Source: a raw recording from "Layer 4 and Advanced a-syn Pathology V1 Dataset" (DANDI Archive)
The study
Alpha-synuclein preformed fibrils, which seed Lewy-like aggregates, were injected into mouse primary visual cortex (V1), and neuronal calcium was later imaged there in vivo. Thy1-jRGECO1a mice were used for the late stage, 11-13 months after injection.

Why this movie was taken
It is one of many recordings made to follow V1 activity, and was not chosen for what it shows. Live mouse 1229 was imaged by two-photon microscopy 11 months after injection; the file does not say whether it received fibrils or was a control. The run is labelled DG, read as drifting gratings; stimulus times are not stored. jRGECO1a, a red calcium indicator in excitatory neurons, brightens when they fire and does not label aggregates. Left: fluorescence at fixed contrast. Right: the same field as dF/F above each pixel's 30th percentile in the clip, 0% (black) to +67% (white); fine speckle is noise, embossed edges are tissue motion. The clip is a 59.6 s excerpt (150 frames, 0.4 s apart, each averaging 4 raw frames taken at 10 Hz), rigidly aligned and smoothed in time and space, so brief events are blurred. No bleaching correction. Scale not recorded; orientation may be rotated or mirrored.

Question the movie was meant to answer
Does fluorescence in this V1 field change during the visual stimulation run, and if so where, when and in how many cells or structures?

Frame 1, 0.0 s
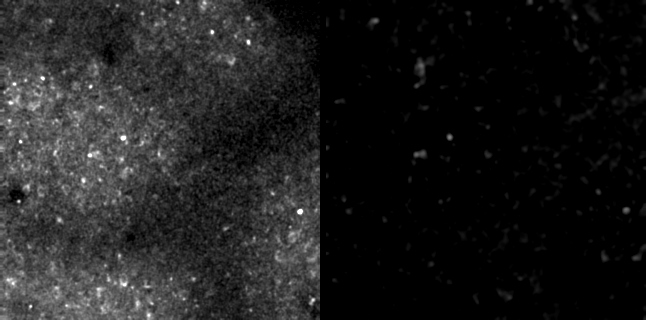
This field is a patch of living primary visual cortex, where excitatory neurons carry jRGECO1a in their cell bodies and in the surrounding mesh of dendrites and axons. When a neuron spikes, voltage-gated channels let calcium in, the sensor binds it and brightens within tens of milliseconds, then fades over several hundred as calcium is cleared. In healthy V1, a drifting grating drives neurons tuned to its orientation and direction, so a sparse, changing subset should respond. The run asks whether that happens in this aged cortex, whose fibril or control status is unknown.

At the start, most of the tissue is near its resting level. Neuropil glows diffusely with a few faint ring-like cell bodies, as expected when indicator is excluded from nuclei; the broad dim bands are probably shadows of overlying vessels, and the small dark hole perhaps a vessel in cross-section. Only a few small patches rise above baseline. One, in the upper part of the field, overlies a faint soma-sized profile and could be a mildly active neuron. The compact round spots coincide with the brightest puncta, which may be indicator-filled lysosomes or lipofuscin, so early bleaching or slight movement could explain them as well as calcium. No coordinated response is visible yet.

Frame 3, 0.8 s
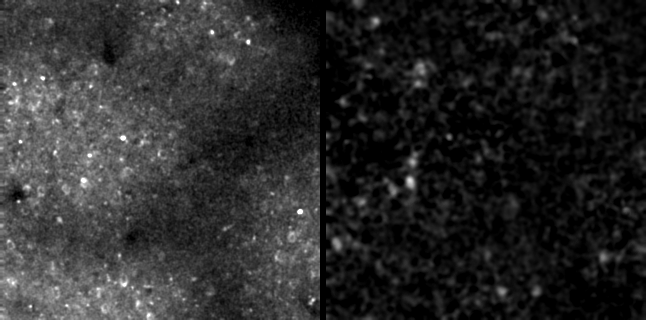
The cortex begins a rise shared by the whole field. Mean fluorescence climbs by roughly a tenth between 0.0 and 0.8 s, in the cell-rich tissue and in the vessel-shadowed bands alike. Neuropil calcium from shared input could do this, because a vessel's shadow dims the neuropil without changing the fraction by which it brightens. Tissue movement or a change in excitation could do it too, so one rise settles nothing. The pattern of cells and puncta shows no abrupt change of focus.

Single-cell activity may be mixed in. The soma-sized candidate noted earlier stays raised, peaking around 0.4 s and then breaking into two patches, and a few other spots appear, one of them near a ring-like cell body. A compact punctum in the cell-rich region brightens and looks larger by 0.8 s; an active cell lying against it or slight movement would both fit. The earlier round spots on the brightest puncta are fading while the field brightens, which favours slight movement over neuronal firing there.

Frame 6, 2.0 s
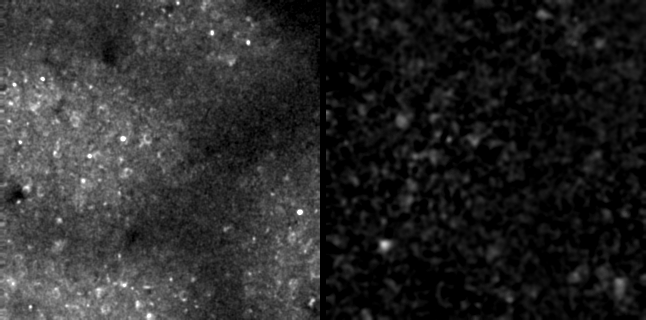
One neuron has probably begun to fire. A soma-sized profile in the dim band below the cell-rich region is faintly raised at 1.2 s, rises sharply by 1.6 s and remains bright at 2.0 s, nearly 40% above the tissue around it. A compact, rounded rise confined to one cell and lasting at least two samples fits calcium entering during a short burst of spikes, then clearing slowly. It is the best candidate so far. Sideways movement of the tissue is far smaller than a cell, but a slight drift in depth could still bring a soma into view, since one or two ring-like cells fade here as others appear.

The shared rise peaks at 1.2–1.6 s and has begun to fall by 2.0 s, so the neuron fires near its crest. That pairing fits common input reaching neuropil and a single cell, though one coincidence is weak evidence. The upper candidate neuron has faded almost to baseline, as a brief transient would, and the enlarged punctum has shrunk to a point. Weak patches elsewhere remain ambiguous.

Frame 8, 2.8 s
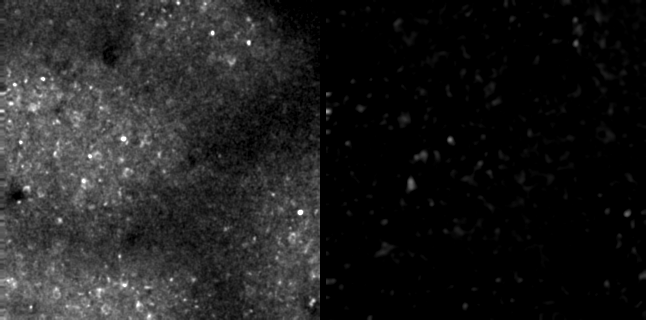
The neuron in the dim band is probably clearing calcium after its short burst. Its soma-sized rise drops clearly by 2.4 s and is only a faint, irregular patch by 2.8 s, a decline over several hundred milliseconds that fits jRGECO1a as pumps and buffers remove calcium. This strengthens the case for a brief transient, although drift out of focus could still mimic it. A second soma-sized patch, in the cell-rich region, holds through 2.4 s and then weakens, so it may be another mildly active neuron.

The small spots that now stand out are less convincing as firing: several lie on or beside bright puncta, including the one that swelled earlier, as slight tissue movement would produce. The shared rise has run its course, with the field falling by 2.8 s to about where it began. Neuropil calcium declining after a brief common input would do this, and the round trip argues against a lasting shift in focus. No new population response appears.

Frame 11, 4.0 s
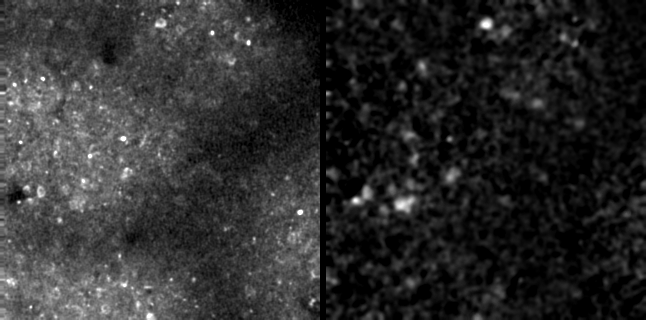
Several neurons probably begin firing within about a second of each other, the first sign of a multi-cell response. Most of the field is near baseline at 3.2 s, when a soma-sized patch at the lower edge of the cell-rich region starts to rise; it strengthens through 3.6 and 4.0 s. A second cell nearby and a ring-like neuron at the upper edge follow, the latter climbing steeply by 4.0 s, and a ring-like cell beside the dark vessel-like hole also brightens. A bright rim around a dark centre fits calcium rising in cytoplasm while the nucleus excludes indicator.

A second shared rise starts with them, lifting the whole field by about a tenth between 3.2 and 4.0 s. Cells and neuropil rising together fits common input better than unrelated single-cell events. Small depth shifts could still exaggerate individual rings, though the overall pattern of cells stays stable. The earlier dim-band neuron stays quiet, consistent with its transient having ended. Without stimulus times, a grating response cannot be separated from spontaneous or arousal-linked activity.

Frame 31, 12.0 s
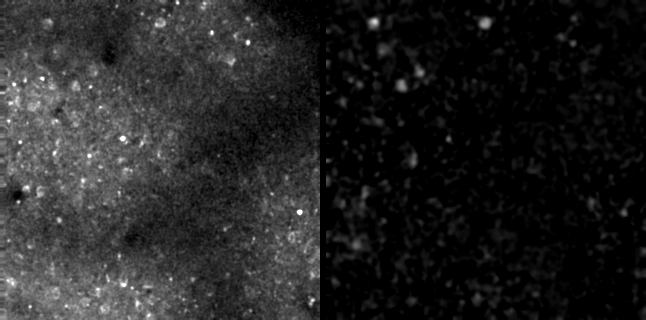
Activity probably passes between different small groups of neurons here, as sparse V1 coding would produce, while the tissue around them rises and falls together. The shared rise under way at 4.0 s lasts until about 5.6 s, a briefer one peaks at 7.2 s, and a weaker one spans 9.2–10.4 s. The lower cell-rich group active at 4.0 s fades with the first of these and is near baseline by 8.0 s. A different cell near the lower edge is raised at 8.0–8.4 s, as the field falls, then fades by 8.8 s. Around 9.6–10.4 s several soma-sized patches rise in the upper cell-rich region, their peaks slightly staggered. Shared input reaching neuropil and some cells together fits, though arousal could do the same.

By 11.2 s the field-wide signal has fallen, yet the ring-like neuron at the upper edge, faint at 8.0–8.8 s, is strongly raised again. This suggests repeated firing in one cell. A second upper-edge cell and a neighbour in the cell-rich region join it and stay elevated at 12.0 s. Their persistence against a quiet background, with no measurable change of focus, favours cell-specific calcium.

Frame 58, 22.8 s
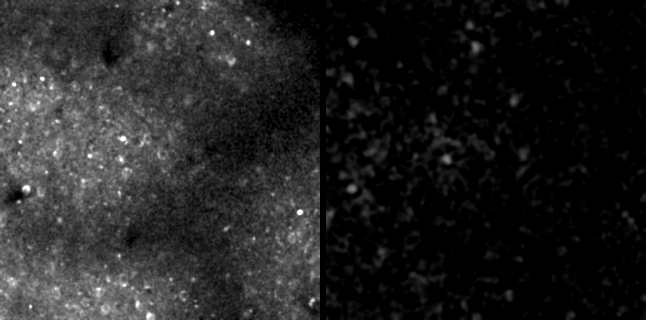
The cortex goes through three shared rises, at 13.6, 17.6 and 21.6 s, probably neuropil calcium driven by common input. The first is the largest so far, about 16% above resting level; the third reaches 14%. Their even 4.0 s spacing also fits the rises near 1.4, 5.2 and 9.6 s, which suggests a trial clock. A ring-like neuron low in the field brightens with each of the three, so at least one cell seems to follow the cycle.

The 13.6 s rise merges into real tissue displacement. From about 14 to 16.8 s familiar rings and puncta vanish and a different pair of puncta appears, then the original view largely returns. Patches that brighten in between cannot be read as firing.

Other cells keep their own time. A ring-like cell a short way from the vessel-like hole bursts near 17 s and again at 20.8 s, each time clearing within about a second. The upper-edge neuron climbs by 20.4 s, stays bright through 21.2 s and drops, strengthening the case that it fires repeatedly. The compact 22.4 s spot coincides with a punctum and is weaker evidence. By 22.8 s the field is quiet.

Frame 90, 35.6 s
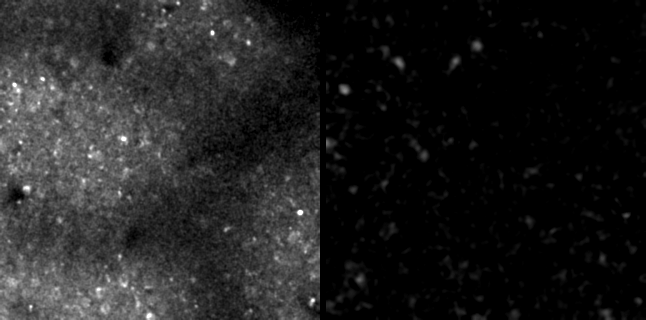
The cortex repeats its shared rise three more times, peaking near 25.6, 29.2–29.6 and 34.0 s, each about 6–8% above resting level. The interval stays close to four seconds, as trial-locked input would produce, and the lower ring-like neuron brightens with or just after each one. The signal covers vessel-shadowed bands, but shadow would scale neuropil light without hiding its fractional rise.

The clearest firing lies between the peaks. A soma in the upper tissue rises from 26.8 s, peaks at 27.2 s and has largely cleared by 28.0 s. The ring-like cell near the vessel-like hole then brightens intensely, to about 60% above its surroundings at 28.4 s, and is back near baseline by 29.6 s. The rounded bright body beside it hardly changes, so calcium in one cell fits better than a focus shift.

Two cells outlast the third rise. An upper-edge soma peaks near 34.4 s and is fading by 35.6 s, while a soma above the cell-rich region brightens more slowly and peaks near 35.2 s. Their separate timing against a quiet background supports cell-specific firing and clearance. The late patch beside the cell-rich puncta is weaker evidence, because one of those puncta also changes.

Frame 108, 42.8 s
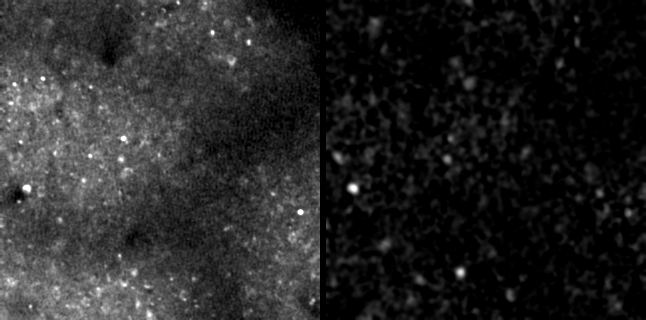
Different neurons probably fire in turn around two more shared rises, and those active at 35.6 s have cleared. The field peaks at 37.6 s and again at 41.6 s, four seconds apart, each time about 9% above resting level. The first is uneven, roughly 6% in parts of the cell-rich tissue and 16% across the opposite side. A uniform change in excitation would not do that; regional neuropil input could, perhaps with some movement. The lower ring-like neuron again follows both.

Single cells peak at other moments. A soma-sized spot near the edge of the cell-rich region rises at 36.0–36.8 s. A patch low in that region is bright by 40.0 s and weakens through 40.8 s. A compact patch at the edge of the dim band, beside the opposite cell group, rises from 40.4 s, peaks at 41.2 s and is gone by 42.4 s, fitting a short burst followed by calcium clearance.

Beside the vessel-like hole, a ring-like cell brightens at 40.8–41.2 s and fades, while the adjacent rounded body, already raised, peaks at 42.4–42.8 s. That body is nearly soma-sized and stays in place, so sideways displacement is unlikely; calcium and a slight focus change both remain possible. A soma-sized patch in the lower tissue is newly bright at 42.8 s.

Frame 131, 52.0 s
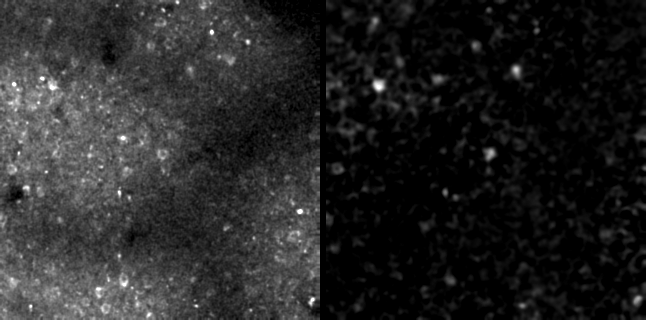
The cortex undergoes its strongest shared rise yet, about 20% above resting level at 45.6 s, and another of 10% near 50.0 s. A ring-like neuron in the upper cell group beside the dim corner lights up by 43.6–44.0 s, stays bright through 46.0 s and clears by 47.2 s. The tissue also shifts slightly from about 43 s, sharpening lower ring-like cells. The large 13.6 s rise likewise came with movement, so a change in the animal's state may amplify both; locomotion increases excitatory visual responses in V1 [PMC5030095], but behaviour was not recorded here.

The clearest cell-specific event follows. A ring-like neuron at the edge of the cell-rich region, beside the broad dim band, is intensely raised from 48.0 to 48.8 s against an almost silent background, over 80% above its surroundings, then nearly back to baseline by 49.6 s. A bright rim and darker centre fit cytoplasmic jRGECO1a reporting a strong burst, and its weaker return at 52.0 s suggests renewed firing.

A ring-like cell near the vessel-like hole peaks around 51.2 s and fades by 52.0 s, while a soma among the upper cell-rich puncta and another in the dim tissue above brighten. The lower patch of 42.8 s decayed by 44.0 s, supporting a brief transient.

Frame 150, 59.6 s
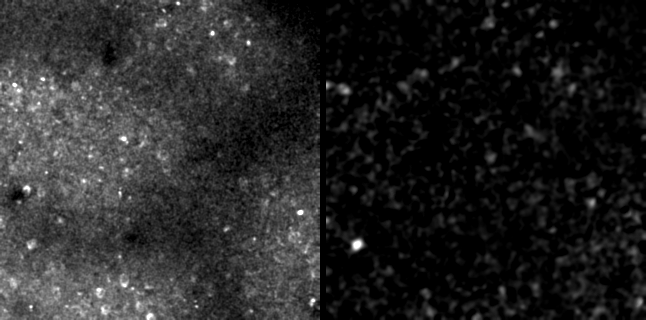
Neurons in the lower tissue probably fire in sequence around another shared rise. One lower ring-like cell bursts at 52.4–53.2 s in a quiet field and clears by 53.6 s. The field then rises to a plateau at 53.6–55.2 s, about 7% above resting level, and recovers in a smaller bump near 56.8 s before returning to baseline by 58.8–59.2 s. The regular four-second beat is less clear here.

The tissue shifts again at about 55.2–56.8 s, blurring familiar structures and bringing back the pair of puncta seen near 15 s, so patches confined to that time are doubtful. The same lower ring-like cell, at most faint at 56.0 s, is nevertheless intensely raised at 56.8–57.2 s, falls at 57.6 s and is almost gone by 58.0 s. Its similar burst four seconds earlier, in steady focus, favours repeated firing and calcium clearance. A soma at the lower edge then peaks around 58.0–58.4 s and fades.

A cell in the dim tissue below the vessel-like hole lights up from 58.8 s, with the field quiet, and is still bright at the end, so its decay is missed.

Over the minute, small, changing groups of cells appear active against recurring shared rises. The timing suggests trials, but nothing here can be attributed to alpha-synuclein pathology.

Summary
In V1, spikes let calcium into excitatory neurons, where jRGECO1a brightens and then fades as calcium is cleared. Two kinds of change run through this minute. The whole field rises and falls on a regular beat, peaking near 1.4, 5.2, 9.6, 13.6, 17.6, 21.6, 25.6, 29.4, 34.0, 37.6, 41.6, 45.6, 50.0 and 54 s, with extra peaks near 7.2 and 56.8 s. The largest are at 45.6 s (20% above resting level), 13.6 s (16%) and 21.6 s (14%).

On top of this, small, changing groups of neurons probably fire, as expected of sparse cortical coding. One soma brightens at 1.6–2.0 s and several more by 4.0 s. A ring-like upper-edge neuron rises around 4.0, 11 and 20.8 s. A ring-like cell near the vessel-like hole is intense at 28.4 s, another in the upper group at 44–46 s, and one beside the dim band at 48.0–48.8 s. A lower one bursts at 52.8 and again at 57 s. Most clear within a second or two.

Tissue displacement is real but limited: familiar structures vanish at about 14–16.8 s and soften at 55–57 s, with a slighter shift from about 43 s.

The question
Yes, fluorescence changes, both across the field and in scattered cells. The shared rise scales with local fluorescence in most of the dim and moderately bright tissue, which argues against stray light as the main cause. Bright puncta do not scale with it although tissue beside them does, which argues against varying excitation. Neuropil calcium is the leading explanation; neuropil responses to gratings are known to be reliable and spatially coherent in mouse V1 [PMC5519560].

About 34 soma-scale sites rise at least 35% above their surroundings outside the two main displacements, and no equal falls occur. Some sit on puncta, so this is an upper estimate of active cells. Pooled single-cell peaks show no preferred moment in the four-second cycle, but a few sites do, the strongest lying on a ring-like neuron in the lower tissue that brightens with most rises from 17.6 to 50.0 s. The four-second beat makes stimulus locking likely, yet without stimulus times or group identity, neither tuning nor an effect of alpha-synuclein can be judged.

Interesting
1. The shared rise repeats every 4.0 s. Four other recordings in the dataset, from three other mice and from this mouse two months later, each have a 3.9–4.0 s component. Breathing or spontaneous rhythms would hardly match so closely, so a common trial clock is likely. Moderate to high confidence in the clock, moderate in a visual response; align with stimulus times and test a blank-screen run.

2. The two largest rises, 13.6 and 45.6 s, come close to tissue movement. Running or arousal may amplify the response, since locomotion increases excitatory visual responses in V1 [PMC5030095], or movement may add to the signal. Low to moderate confidence; test with running, pupil and motion traces.

3. The rounded body beside the vessel-like hole is nearly soma-sized, is present from the start and brightens in bouts from about 17 s, strongest around 40–46 s. It stays in place, so sideways displacement is unlikely. A perivascular neuron with slow calcium changes or a small focus change remain possible. Low confidence; test with volumetric imaging and a calcium-insensitive second channel.

4. Very bright puncta persist all minute. Indicator-filled lysosomes are the best fit, because jRGECO1a puncta carry LAMP-1 [PMC4846379] and Thy1-jRGECO1a mice accumulate indicator in lysosomes [PMC6181368]; lipofuscin is an alternative. Moderate confidence; test spectrally and with LAMP1 and phospho-synuclein staining.

